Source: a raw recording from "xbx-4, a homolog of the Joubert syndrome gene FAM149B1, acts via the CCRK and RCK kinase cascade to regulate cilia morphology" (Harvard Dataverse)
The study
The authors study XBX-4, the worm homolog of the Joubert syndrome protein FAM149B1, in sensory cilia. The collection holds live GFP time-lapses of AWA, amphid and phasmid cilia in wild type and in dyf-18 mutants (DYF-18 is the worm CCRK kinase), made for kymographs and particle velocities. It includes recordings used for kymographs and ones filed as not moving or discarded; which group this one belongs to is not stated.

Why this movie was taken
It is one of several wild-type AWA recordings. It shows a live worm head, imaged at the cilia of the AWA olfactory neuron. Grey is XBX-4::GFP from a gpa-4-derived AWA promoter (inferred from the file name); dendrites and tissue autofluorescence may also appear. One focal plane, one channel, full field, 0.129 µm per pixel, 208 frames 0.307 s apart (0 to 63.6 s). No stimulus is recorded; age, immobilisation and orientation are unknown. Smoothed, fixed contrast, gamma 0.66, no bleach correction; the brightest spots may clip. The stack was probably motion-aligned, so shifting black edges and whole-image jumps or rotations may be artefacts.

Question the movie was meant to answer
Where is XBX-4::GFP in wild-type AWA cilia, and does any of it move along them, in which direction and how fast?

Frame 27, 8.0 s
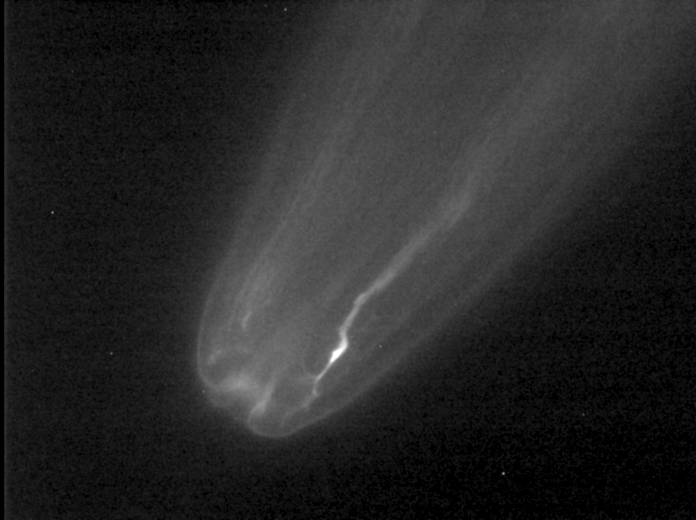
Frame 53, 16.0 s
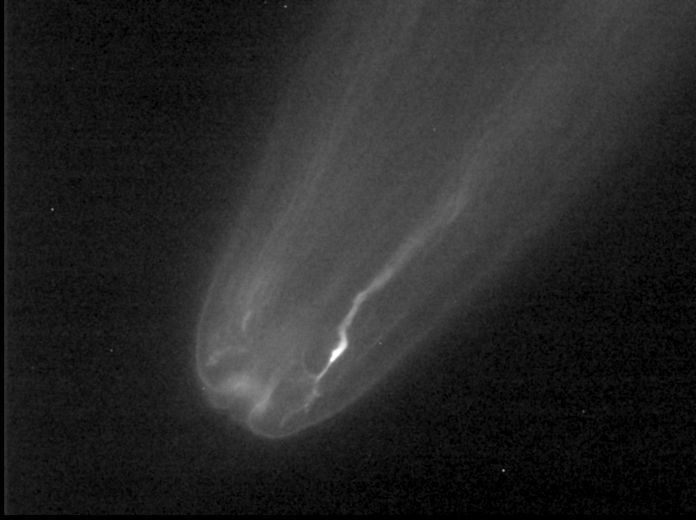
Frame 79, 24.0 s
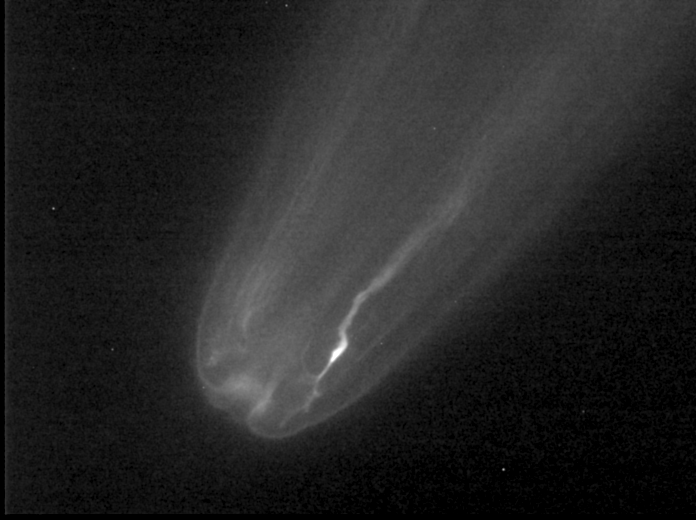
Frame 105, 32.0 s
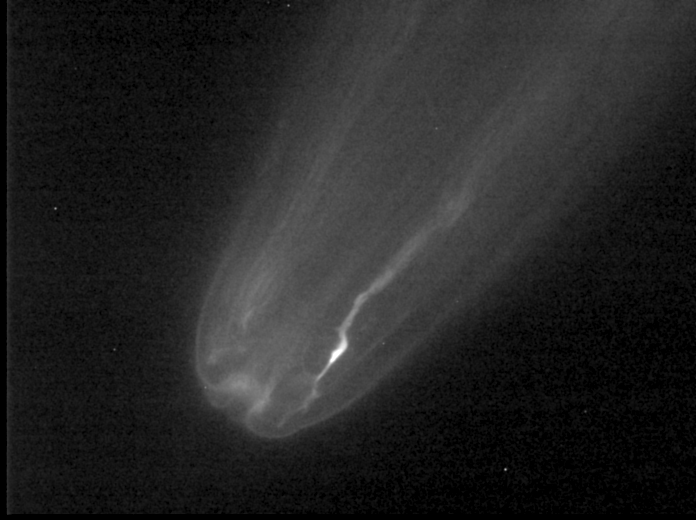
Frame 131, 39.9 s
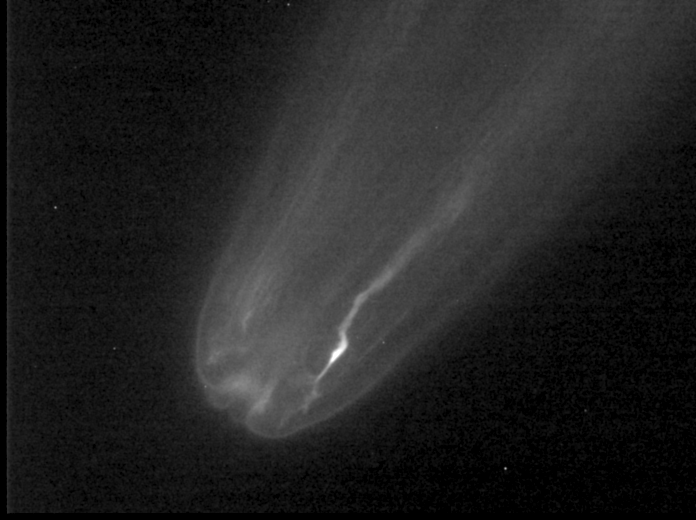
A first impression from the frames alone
XBX-4 moves outward at a pace closer to kinesin-II alone than to the two-motor trains of other worm cilia. Frames, as recorded in the notes: faint brightenings of a few percent move toward the nose at about 0.4 to 0.7 µm/s, with an overall drift near 0.5 µm/s. Tissue beside the cilium and the dendrite lack this drift. The contact sheets are too coarse to show it again. Known: trains driven by both kinesin-2 motors in other C. elegans cilia run at 0.7 to 0.8 µm/s, and kinesin-II alone at about 0.5 µm/s. Inference: AWA's proximal cilium may rely mainly on kinesin-II, XBX-4 may ride a slow subset of trains, or all IFT may be slow in this immobilised worm. A process tilted out of the focal plane would also lower the apparent speed.

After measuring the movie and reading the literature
Outward XBX-4 flow is likely; slowness isn't shown
In one worm, faint patches of the cilium protein XBX-4 drift outward along the AWA cilium, but the "unusually slow, single-motor" speed depends on how it is measured and fits ordinary ciliary transport that may start slowly at the base and speed up.

What cannot be tested comes first. There is no second colour, motor mutant, z-stack or transition-zone marker, so neither the motor nor tilt can be decided. All speeds below come from one cilium.

In this worm XBX-4::GFP fills the AWA dendrite, a clipped swelling at the cilium base and a thin stalk that bends toward the nose. The first reader saw faint outward brightenings at 0.4 to 0.7 µm/s and suggested the pace of kinesin-II alone.

The drift is probably real but thin. The space-time correlation advances 0.13 to 0.58 µm over one to four frames. Shear averaging peaks at +0.50 to +0.55 µm/s in both halves, while neighbouring tissue shows no consistent drift. It survives regression of axial shifts. Yet it is only 2 to 2.6 sd above time-reversed blocks, 9 of 13 blocks lean outward, and the dendrite control is noisy.

The slow speed does not hold up as a motor signature. Delays between fixed points give 0.45 to 0.77 µm/s near the base and 0.82 to 1.13 farther out, and 0.58 to 0.62 over the whole stalk. The six strongest streaks run from 0.55 to 1.25, median 0.7. Synthetic 0.5 µm/s trains added to the cilium's own time-reversed background reached the real distal values in at most 3 % of runs. Broad 0.75 or accelerating trains return an apparent 0.5. However, uniform or broad 0.75 trains also miss the distal values (0 to 5 %) and exceed the whole-path speed, and no injected model fits everything.

A slow start followed by faster travel is the simplest reading, and is inferred, not shown: the bootstrap favours acceleration for short steps (0.92, 0.89) but not the longest (0.53). In phasmid cilia kinesin-II goes through the transition zone at 0.1 to 0.35 µm/s and speeds up beyond it as OSM-3 takes over (PMC11043347). A slow AWA base would be ordinary.

Of five other movies, AWA-wt_067 (7 of 9 blocks) and the mutant AWA-dyf-18_029 (4 of 8) show outward delays of 0.44 to 0.88 µm/s, neither significant; three are silent or unusable; none repeats a secure 0.5.

The deposit record says the authors made kymographs and quantified XBX-4 velocities in AWA; the paper's text could not be opened. AWA stalk IFT has also been measured with OSM-6. What remains new is at most a hint of acceleration in one cilium.

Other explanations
1) Slow, kinesin-II-dominated transport in the proximal AWA stalk: about 15 %. For: frame-lag 0.42-0.53, proximal delay 0.45 and whole-path 0.58. Against: distal delays of 0.8 to 1.1, not reproduced by 0.5 trains. No motor test.
2) Two-motor trains of one speed near 0.7, with tilt or spread lowering the lag value: about 15 %. For: six strongest streaks have median 0.7; whole-path range 0.50-0.88. Against: distal values above and whole-path below those of injected 0.75 trains. Tilt untestable in one plane.
3) Residual jitter, focus change, bend geometry or registration producing the drift: about 10 %. For: only 9 of 13 blocks outward, 2 to 2.6 sd, dendrite not clean. Against: survives common-mode and axial-shift regression, present in both halves, absent from tissue lines.
4) XBX-4 on a slow train subset, or all IFT slow in this worm: not separable without an IFT marker; counted within 1.

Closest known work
Nearest opened: PMC11043347: single-molecule entry in phasmid cilia; kinesin-II slow through the transition zone, then gradual acceleration during handover to OSM-3. Same: slow start, faster beyond. Differs: phasmid neurons; motors, dynein and tubulin, not XBX-4. Left as new: at most a hint of the same profile for XBX-4 in one AWA cilium.
PMC11593760 (opened): OSM-6 anterograde movement measured in the AWA stalk (values in S2 Table, not readable); AWA IFT is abolished in kap-1; osm-3(ts) at the restrictive temperature. Same compartment; different protein, and motors not separated in the passages read.
PMC8692433 (source; tried, not openable): by its record, XBX-4 particle velocities in AWA.
PMC13126320 (opened): xbx-4 behaviour; no transport measurement in the passages read.
PMC6482063 (Maurya 2019; tried, not openable): cited for AWA IFT methods.

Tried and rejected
Global registration only, replaced by local registration. First dendrite trace ran off the ridge, redone, still not a clean negative. Two scripts failed (checks in part, 14), rerun in a check. Slow stationary changes dominated other movies, so clean windows and a faster high-pass were used. Undefined shear values in short movies are not used. Local delays at the first 0.4 µm and some bands came out inward or changed with filtering. Time-reversed background, added to test whether correlated noise inflates distal speed, did not do so for 0.5 µm/s trains, but inflated some proximal short-step values for weak 0.75 trains. Inward movement: not convincing, but injected -1.1 µm/s trains in a mixture were barely detected (ratios 1.3 to 1.6), so its absence is not shown.
Processing: the 0.8 px smoothing spreads signal in space within a frame and cannot make a time-lagged drift; the authors' motion alignment and 8-bit clipping could, through axial shifts, but regressing these out left the drift. Frame interval 0.307 s makes single-step delays coarse.

